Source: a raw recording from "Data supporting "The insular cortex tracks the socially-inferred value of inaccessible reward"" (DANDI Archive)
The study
Male mice learned that a cue predicts a chocolate milkshake. On separate days they got the cue with the reward out of reach while three, one or no other mice could get it. The authors ask how the anterior insular cortex represents a reward only others can reach, and whether exclusion changes responses to pain.

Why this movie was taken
It is one of many recordings made to compare these conditions; nobody chose it for what it shows. This is a tone-only control: the cue plays but no mouse can reach the milkshake. Awake wild-type C57BL/6J male Cage19-M2, intermediate social rank. A head-mounted one-photon miniscope images GCaMP7f (brighter when neurons are active) through a GRIN lens. Left: fluorescence. Right: dF/F of the same field against each pixel's 25th percentile in this clip, -5.6% (black) to +46.3% (white). The clip is 59.7 s, 200 frames about 0.3 s apart, each averaging 3 raw frames, from 15.9 min into a 54 min session. Cue times and scale are not given. The stored movie was motion-corrected and apparently spatially filtered, so dF/F is only relative and dark halos may be artefacts; bleaching is uncorrected.

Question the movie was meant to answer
What activity, if any, do insular cells show during a session in which no mouse can reach the reward?

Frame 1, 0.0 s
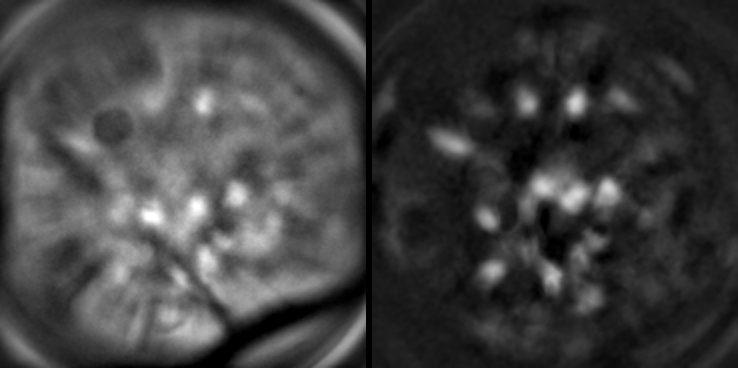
The anterior insular cortex of this awake mouse combines signals from the body, taste and social surroundings, and the session asks what its neurons do when a learned cue plays but no mouse can reach the milkshake. Each neuron carries GCaMP7f: spikes open voltage-gated calcium channels, calcium binds the sensor's calmodulin domain, and fluorescence rises quickly, then decays as calcium is pumped out and the sensor releases it. A glow therefore reports recent spiking, but how far back it reaches depends on how fast the cell clears its calcium, and an indicator is itself a calcium buffer that alters those kinetics (PMC11550887). Blood vessels absorb light and cross the tissue as dark branching bands, with out-of-focus neuropil filling the space between somata.

The network is already active as the clip opens. Roughly a dozen compact, soma-sized spots stand above their own low baseline, with a cluster of three near the centre among the strongest, while much of the surrounding tissue stays near baseline. This patchiness favours a subset of neurons firing over a uniform rise in neuropil or the effect of bleaching, though bleaching could lift early values slightly. Dark pockets beside active cells may come from filtering, so I would not read them as inhibition. Whether a cue, movement or spontaneous activity drove this firing cannot be told, since cue times are unknown.

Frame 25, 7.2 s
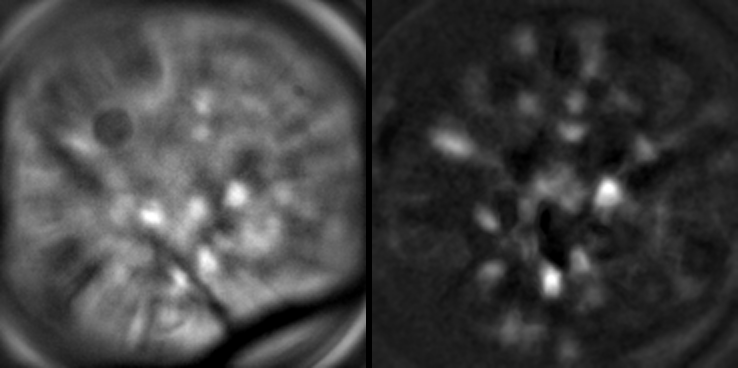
Activity is passing from one subset of insular neurons to another, with no sign of the active cells rising or falling together. Two cells of the central cluster and the pair nearer the top of the field fade at a similar pace, each losing about 40-60% of its signal in 7 s. In cerebellar axon terminals jGCaMP7f halves in about 0.1 s after one to ten spikes (PMC12045362), so something prolongs the signal here. The shared pace fits slow calcium clearance after heavy firing, which the indicator's own buffering would lengthen, at least as well as spiking that tapers separately in each cell. Bleaching could add to the fading, but cannot explain why other cells brighten meanwhile.

The third member of the cluster dims at first, then brightens sharply between 4.8 and 6.0 s and is among the strongest cells by 7.2 s, as expected from a fresh burst of spikes. Its independence suggests that the three are not driven as a unit. A neuron below the cluster rises in two steps, to a first peak near 2.4 s and, after sagging until about 4.2 s, to a higher level by 6-7 s, probably two bouts of spiking. One beneath the upper pair is well lit by 3.6 s, and another toward the side rises until about 4 s and partly subsides. The elongated source sags slightly, then recovers. These staggered onsets resemble ongoing activity more than one shared cue response, though a cue cannot be excluded.

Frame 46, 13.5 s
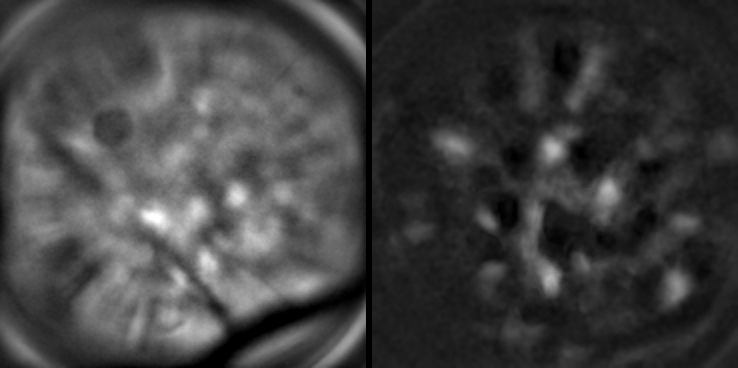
The active subset of insular neurons is turning over again: cells that dominated at 7.2 s wind down while others join at different times. The strongest neuron of the central cluster and the one below it hold for a few seconds, then fade, losing about a third of their signal by 13.5 s. That is close to the pace of the earlier faders, so calcium may simply be clearing after their firing eased; a graded fall in spike rate would look the same. The elongated source also weakens, and the small neurons above the cluster fade.

Meanwhile a neuron just above the cluster starts to rise at about 9.5 s, is prominent by 11.4 s and levels off near 13 s. A climb lasting some 3 s suggests a run of spikes more than one brief burst. A cell near the large vessel ramps up more slowly, reaching its brightest at 13.5 s, and one near the top of the field flares around 11.4 s, then subsides. Bleaching cannot explain these rises, and their staggered timing still argues against one shared drive.

The strand brightening beside the thin vessel is ambiguous: it could be neurites or neuropil.

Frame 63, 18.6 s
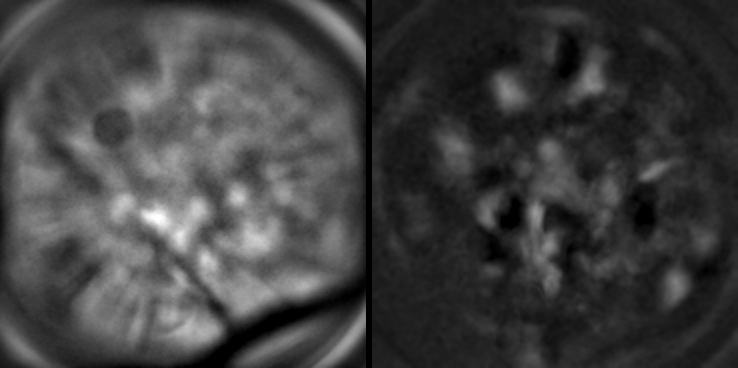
Firing moves on again: the neuron just above the central cluster, which had levelled off, dims steadily from about 14.4 s, and the cluster's strongest member keeps falling until little stands out. Both lose more than half of their signal in about 5 s. Since cells with different histories fade at much the same rate, this probably shows calcium clearing once firing drops, and it does not tell whether spiking stopped abruptly or tapered. The elongated source also becomes weaker and more diffuse, while the cell near the large vessel stays active with only slight dimming.

New activity appears elsewhere. Toward the top of the field, one neuron emerges near 16.2 s and climbs through 18.6 s, while signal across from it first fades, then recovers from 16.8 s. Their overlapping rises could reflect shared input, but one coincidence is weak evidence. A compact spot also develops beside the thin vessel by 17.7 s as the lower end of the neighbouring strand fades. It is probably a separate neuron, although the strand itself remains ambiguous.

A narrow streak to the side of the cluster strengthens after 16.2 s; its shape suggests a neurite or neuropil more than a soma.

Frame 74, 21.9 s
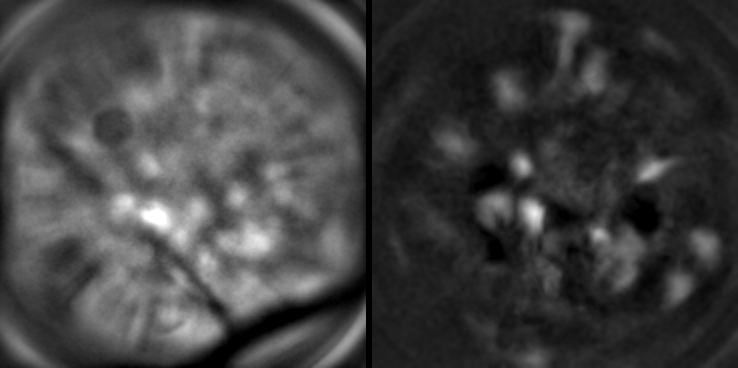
Several insular neurons join within about a second, while others wind down. A compact neuron above the thin vessel starts to rise at about 18 s, is brightest near 20.7 s and stays lit, probably through repeated spiking. From about 18.3 s a spot and the broader patch beside it brighten, as does a neighbour of the cell near the large vessel. Common input, a cue or movement could explain this overlap, but with so many cells switching on independently, a grouping this tight is also expected by chance.

A second set follows. The strand's upper end becomes a strong, soma-shaped source by 21.9 s, matching the brightest cell in the fluorescence, so part of that strand is probably a neuron. The side streak likewise now looks more like a cell body with a tapering process. Meanwhile, the diffuse central signal and both upper neurons fade, so these rises are not shared by all active cells.

The new band at the top edge could be neuropil; a vertical source beneath it begins to brighten at about 21.5 s.

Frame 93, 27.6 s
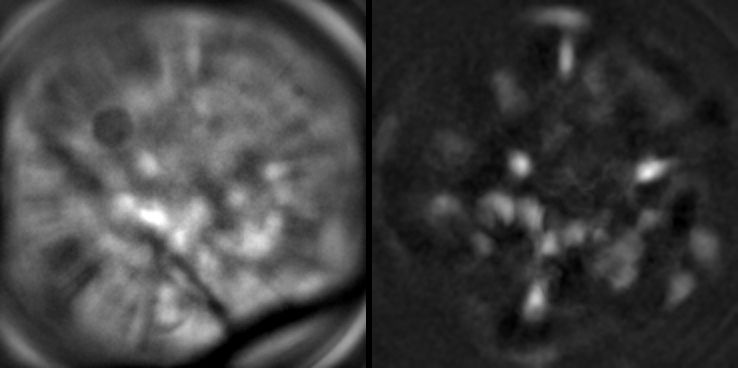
Firing shifts again, first strengthening in neurons already active, then recruiting new ones. The tapering cell at the side climbs to a peak around 24.6-25.8 s and remains strong, which supports reading it as a neuron and its process. Near the top of the field, the vertical source climbs steeply from 21.9 s to a peak near 24.3 s, one of the largest rises of this interval, then eases, as expected from a strong bout of spikes followed by slow calcium clearance. The bright source at the strand's upper end loses about 40% of its signal over 5 s, the pace at which other cells have faded. The compact neuron above the thin vessel dims slightly until 24.6 s, then rebounds to a peak near 26.4 s, consistent with renewed spiking.

A neuron low in the field, beside the thin vessel, emerges at 25.8 s and is among the strongest by 27.6 s. From 26.7 s several fainter cells join, including one just beyond the fading source. This second loose grouping could reflect shared input, a cue, movement or chance, while the upper neurons' fading shows that not every cell takes part.

The dark pocket below the tapering cell fills from about 24.5 s although that cell stays bright, and by 27.6 s a faint soma-sized source stands there. A filter halo alone does not explain this; a neuron at that site is probably starting to fire.

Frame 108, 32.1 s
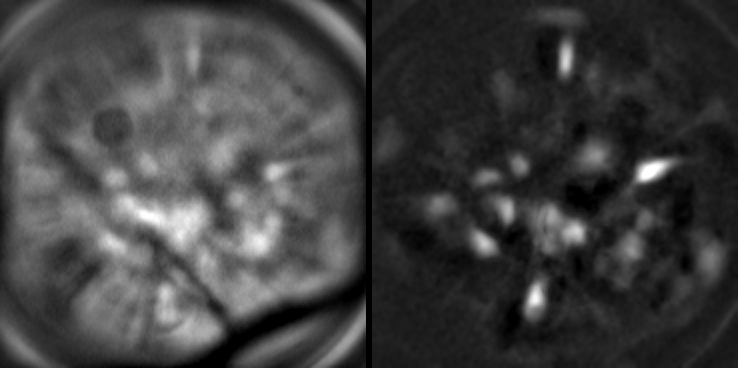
Insular activity turns over once more, through new recruitment and renewed firing in cells already active. A neuron on the far side of the thin vessel from the compact neuron rises from 28.2 s and is strong by 30.0 s, while a central cell climbs until about 30.6 s and holds. A small source next to the compact neuron then emerges near 30.0 s, and a broader, softer one between that neuron and the tapering cell follows from 30.6 s, perhaps a slightly out-of-focus soma.

From about 30 s the tapering cell brightens further, the vertical source near the top of the field recovers, and the low neuron rebounds by 32.1 s, all consistent with fresh spiking. Their overlap could reflect shared input, a cue or movement. The compact neuron meanwhile declines steadily, again arguing against a uniform rise.

The top-edge band fades as the source beneath it strengthens, so they are probably separate. The dark area below the new soft source deepens as that source brightens, which fits a filter halo better than demonstrated inhibition.

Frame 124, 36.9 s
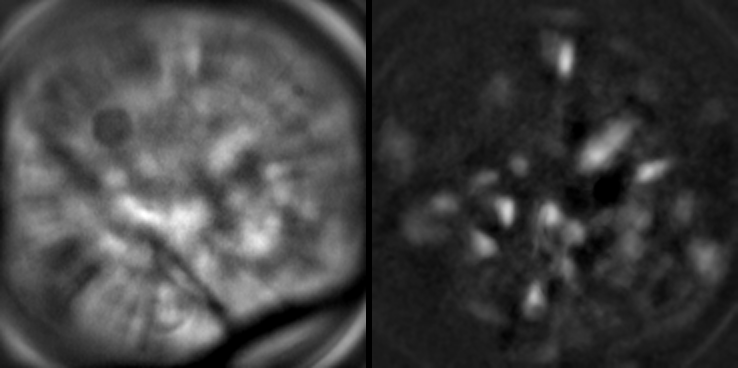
Activity shifts between neighbouring insular neurons while several earlier leaders wind down. The soft source climbs until about 34 s, then its signal extends away from the centre through 36.9 s as its original end dims slightly. The later rise of the extension favours a second, overlapping neuron over the single out-of-focus soma I suggested, although a delayed calcium rise in a process could look similar. Nearby cells stay in place, so tissue movement is unlikely. The dark pocket alongside deepens and now centres on the site of the opening cluster's third neuron, whose long glow has gone. That cell's return to rest therefore contributes, along with any filter halo, and neither establishes inhibition.

The tapering cell and low neuron decline over several seconds at the pace of earlier faders, as their calcium clears. The central cell also dims, while its immediate neighbour sharpens and brightens from about 35.7 s and a faint source appears below them. A neuron hugging the thin vessel strengthens around 35 s. At about the same time, signal appears beside the fading vertical source near the top, which itself recovers from about 36 s. The local rises show that only some neurons are being recruited, but neighbours exchanging brightness cannot establish that one excites the next, because each fade may simply be leftover calcium.

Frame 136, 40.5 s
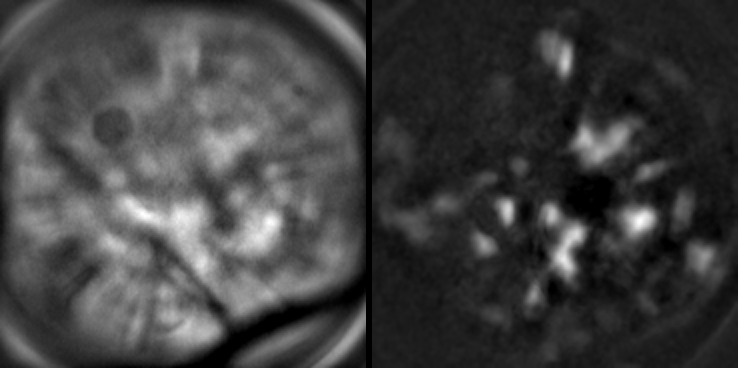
Insular activity now concentrates in neurons that had been faint, while earlier leaders keep winding down. The faint source below the central cells brightens from about 37.5 s, and the part just above it follows from about 39 s. By 40.5 s they form one strong, branched shape, probably overlapping neurons, though a soma with a calcium-filled process could look similar. Across the dark pocket, a diffuse patch sharpens over 37.8-40.5 s into a compact soma that ends among the brightest. That gradual climb suggests accumulating spikes more than one brief burst.

A new lobe grows on the inner side of the soft source from about 37.5 s while its original axis stays lit, strengthening the case for several overlapping cells. The pocket widens along with it, again as a filter halo would. Near the top, the vertical source peaks around 38 s, then dims as its neighbour rises.

These overlapping rises could share an input, a cue or movement, but the tapering cell and the low neuron fade steadily, so not every active cell is driven.

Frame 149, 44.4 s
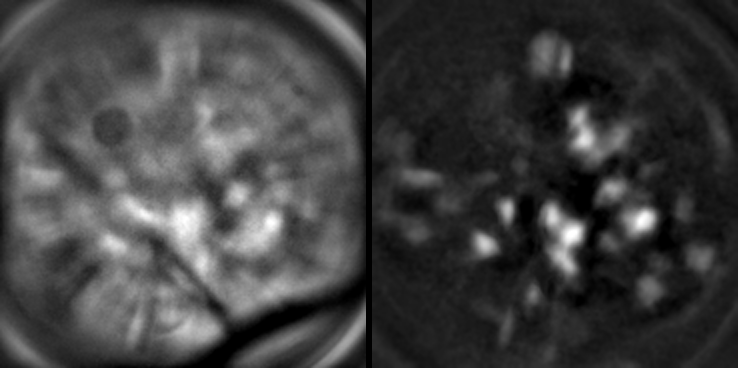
Insular neurons that looked merged now separate by their timing, as new cells join around them. In the branched shape below the central cells, the upper part climbs to a plateau by about 43 s while the lower part dims, favouring two overlapping neurons over one soma with a process. The inner lobe of the soft source likewise surges from 41.1 s to a peak near 42.6-43.2 s as the original axis fades, probably a fresh burst in its own cell. A further lobe then extends from it at 43.8-44.4 s, either another neuron or a process filling with calcium.

A neuron at the pocket's edge emerges by 41.7 s and is clear by 42.6 s. It sits where the third member of the opening cluster burst at 5-6 s, so that cell has probably fired again after about half a minute of fading and quiet, and part of the pocket was its own resting soma. Another neuron appears low on the same side and builds until about 43 s. Their near-simultaneous onset could reflect shared input, a cue, movement or chance. The compact soma across the pocket stays strong, consistent with continued spiking, but the vertical source near the top fades, so activation remains selective.

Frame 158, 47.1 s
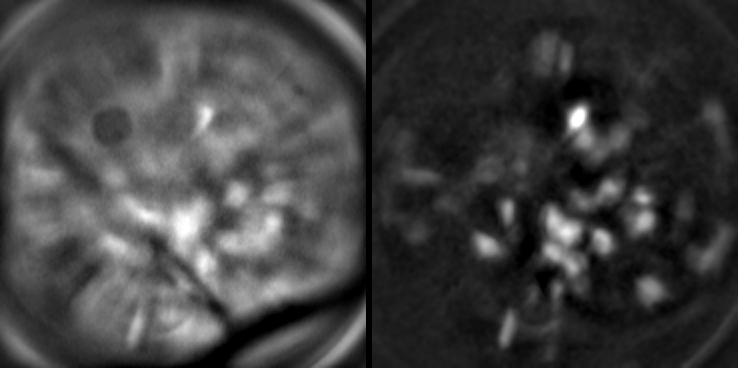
Insular activity moves between adjacent neurons, with one cell bursting strongly. In the V-shaped group above the centre, the uppermost neuron brightens steeply from 44.4 s, dominates its partner by 45.3 s and peaks near 46.5 s, a climb of two to three seconds that suggests repeated spiking. The raw fluorescence now shows a soma tapering into a thin process, so calcium has probably risen in the proximal neurite too. The cell just below dims meanwhile, which marks them as separate neurons. The darkening around the bright cell fits a filter halo.

Other exchanges occur lower down. A faint cell between the central cluster and the strong neuron beyond it, at the spot that lit up near 20 s, climbs steadily until 47.1 s, suggesting a second round of spikes in the same neuron. That strong neuron fades while a small one directly above it emerges by about 45.3 s, and a curved extension grows from another active cell by 46.8 s, either a neurite or an overlapping neuron. Each fade runs at about the rate calcium has cleared elsewhere, so these need not be handovers in which one cell silences another. Shared input, a cue or movement could link the rises, but they leave many active cells out.

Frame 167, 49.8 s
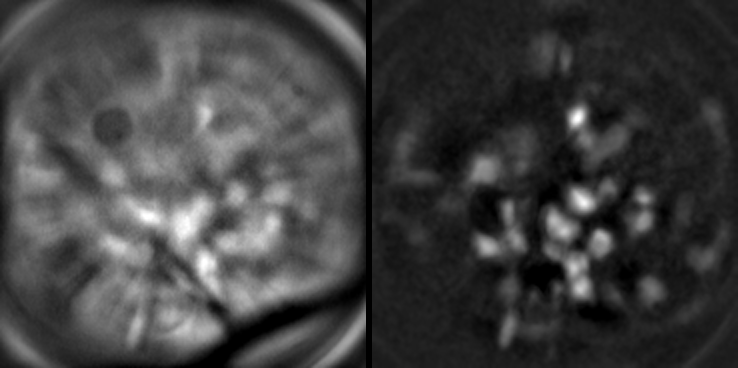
Insular firing spreads into several neighbouring neurons, while earlier leaders ease off. Just above the central cluster, the curved extension of 46.8 s proves to be a neuron of its own: it has climbed continuously since about 45 s and dominates by 49.8 s as its partner dims. It lies within about half a soma's width of the opening cluster's middle member, so it may be that cell firing again or a close neighbour. Below the cluster, the lowest active cell strengthens and another directly beneath it emerges, becoming distinct by 48.6 s and still rising. Across the field, a diffuse patch beside the thin vessel condenses into a soma-sized source from 48.0 s, and a small cell appears next to the compact soma there.

These overlapping, gradual rises suggest accumulating spikes and could share an input, a cue or movement. The intensely bursting upper neuron, however, has been dimming since about 47 s, and the cluster's main cells and the pair beyond it also weaken, so recruitment remains selective. The climbing cell beside the cluster peaks near 48 s and starts to decline, so its burst has ended or eased. The dark pocket below the cluster deepens beside the newly bright cells, as a filter halo would, though it also lies next to the neuron that was bright there early in the clip.

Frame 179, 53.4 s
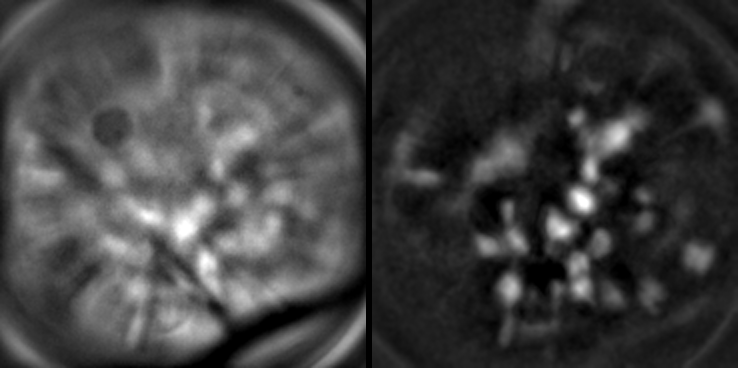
Insular activity passes across the V-shaped group: the uppermost neuron, so intense at 47 s, keeps fading over several seconds as the broader arm beside it climbs from about 50 s to become one of the strongest sources. A narrow extension below that arm appears by 51.0 s and sharpens into a compact spot by 52.2 s. Raw fluorescence also shows the pair, but their shared rise fits either two neurons with common input or one soma with a calcium-filled process.

The dominant cell above the central cluster stays bright, probably through repeated spiking, and the cluster's main cell rebounds from about 51.6 s. A neuron low beside the thin vessel builds steadily, while a compact source near the lens edge emerges by about 52.5 s. The soma-sized source I described as condensing at 49.8 s now broadens, so overlapping cells or neuropil may contribute.

The formerly climbing cell and the pair beyond it fade, so recruitment remains selective; a cue or movement cannot be excluded. The thin streaks near the upper edge are probably out-of-focus processes or lens distortion.

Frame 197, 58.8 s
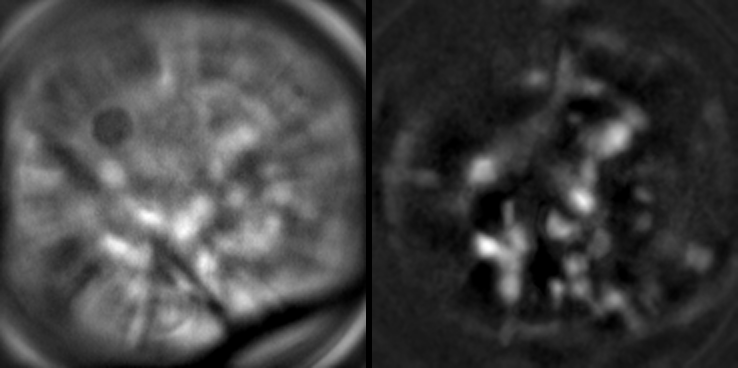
Insular firing first gains a small group of cells, then passes to neurons on the far side of the thin vessel. Between 53.4 and 54.6 s a neuron beside the thin vessel jumps, two faint sources low in the field below the cluster join, one of the pair below the cluster rebounds, and the broad arm keeps climbing to its peak near 55 s. Across the vessel, one cell weakens until about 56 s, then climbs to become the strongest source by 58.8 s, also in raw fluorescence, probably through renewed spiking. Signal meanwhile fills the gap between its neighbour and the low neuron, perhaps another neuron or neurites. The broad patch fades while the compact soma at its end re-emerges from 57.0 s, supporting the earlier suggestion of overlapping sources.

Several small sources near the top also rise around 57-58 s. Shared input, a cue, movement or chance could explain this overlap; the faint band below them is probably neuropil. The dominant central cell stays active, but the cluster's main cell, the pair below and the spot under the broad arm fade, at the pace seen throughout. Over this clip, insular activity persists as shifting subsets without accessible reward; without cue times, it cannot be tied to the tone.

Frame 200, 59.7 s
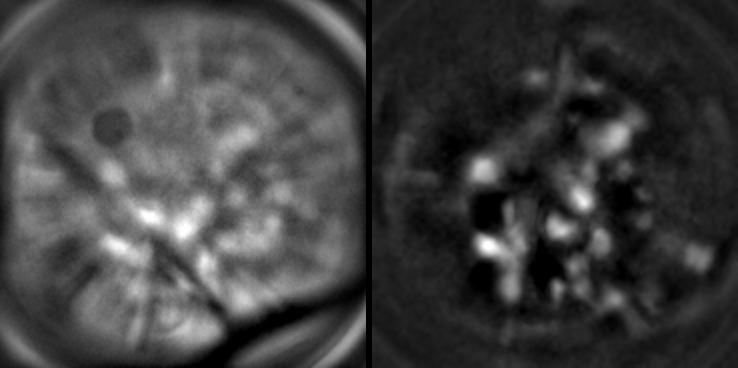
Most of the active insular set holds through the last second, with firing shifting only locally. The strongest neuron across the thin vessel and the dominant central cell stay bright, probably through continued spiking, since GCaMP7f signal would otherwise have begun to decay. A neuron beside the cluster's main cell brightens progressively from 59.1 to 59.7 s, as expected from a fresh burst. The main cell itself recovers slightly, so its fading at 58.8 s was not a lasting shutdown.

Meanwhile the pair below and the spot under the broad arm dim further, so this is still selective recruitment rather than a shared rise. A faint source next to that spot stands out only in the final frame, too late to confirm as an onset. The dark pockets deepen around active cells, which could reflect filtering or reduced neuropil signal and does not establish inhibition. The clip ends with activity still in progress and its trigger unknown.

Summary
GCaMP7f reports calcium entry during spiking, so each glowing soma marks recent firing in an anterior insular neuron. Activity was present throughout the minute and kept changing membership. At 0.0 s about a dozen cells were active, including a central cluster whose members soon rose and fell separately; its third member appeared to fire again at 42-45 s. Several cells came on near 18-22 s, followed by the tapering side cell and the vertical source near the top, and more near 26-28 s. From 32 to 41 s activity moved through overlapping sources near the dark pocket. An upper neuron fired strongly at 45-47 s, then faded as the arm beside it rose to a peak near 55 s. Around 45-50 s several cells near the centre joined. At 59.7 s neurons beside the thin vessel and in the centre were still bright.

Most signals rose over about 2-6 s and then halved in roughly 5-8 s, at a similar rate in many cells. jGCaMP7f itself can be far faster (about 0.1 s in cerebellar axon terminals, PMC12045362), so the slow fade probably reflects calcium clearance and indicator buffering, or the recording's processing, at least as much as tapering spike rates. Overlap between bright cells therefore overstates how long they fire together. Multi-second rises suggest runs of spikes. Rises beside simultaneous declines argue against bleaching or a drive common to all cells. Shared input to subsets remains possible.

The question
Partly answered. Insular neurons were active in this tone-only session: different subsets switched on at different times, each leaving a signal that lasted many seconds. The frames at 0.0, 21.9, 36.9, 49.8 and 59.7 s show different combinations of active cells. The looser groupings, the densest of them near 18 s, are no tighter than independently timed cells would give; a burst shared by a dozen cells would have stood out, but a smaller shared response could be missed. Cue times are missing, so no onset can be assigned to the tone, movement or spontaneous activity. A diffuse field-wide rise cannot be judged, because the stored movie's mean brightness stays within about 0.4% and active cells carry dark surrounds, as spatial filtering would produce. Turnover of single cells with slow fades also appears in a one-minute clip from the same mouse while three others had the reward, and in two other mice's tone-only sessions, so this pattern by itself does not mark an unreachable reward. dF/F is only relative, so firing rates and inhibition cannot be judged.

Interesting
1. Adjacent neurons seemed to trade activity (44-47 s, 51-53 s), but an onset coincided with a neighbour's decline no more often than in time-shuffled data (29% in both). Slow decay makes such exchanges common by chance, and filter halos add to the impression. Confidence that local competition is shown: low. Test: extract sources from unfiltered data, deconvolve, compare neighbours with shuffled timings, then use two-photon imaging while perturbing interneurons.

2. The central region was more densely active at 49.8 s, with about 12 sources above 15% dF/F, than at 21.9 or 36.9 s (6-7), against the direction of bleaching; by 59.7 s it was back to about 7. Arousal, movement or a cue could recruit more cells. Confidence is moderate for the count in this clip, low for any cause. Test: count events across the session and align them to cues, pupil and movement.

3. The central dark pocket at 34-37 s lay largely over neurons that had glowed earlier, and one of them lit again at 42 s. A cell active for much of the clip raises its own percentile baseline, so its resting state looks dark; halos deepen it, since firing cells darken a ring around them. Confidence is fairly high that neither sign means inhibition. Test: use a session-long baseline and unfiltered data.

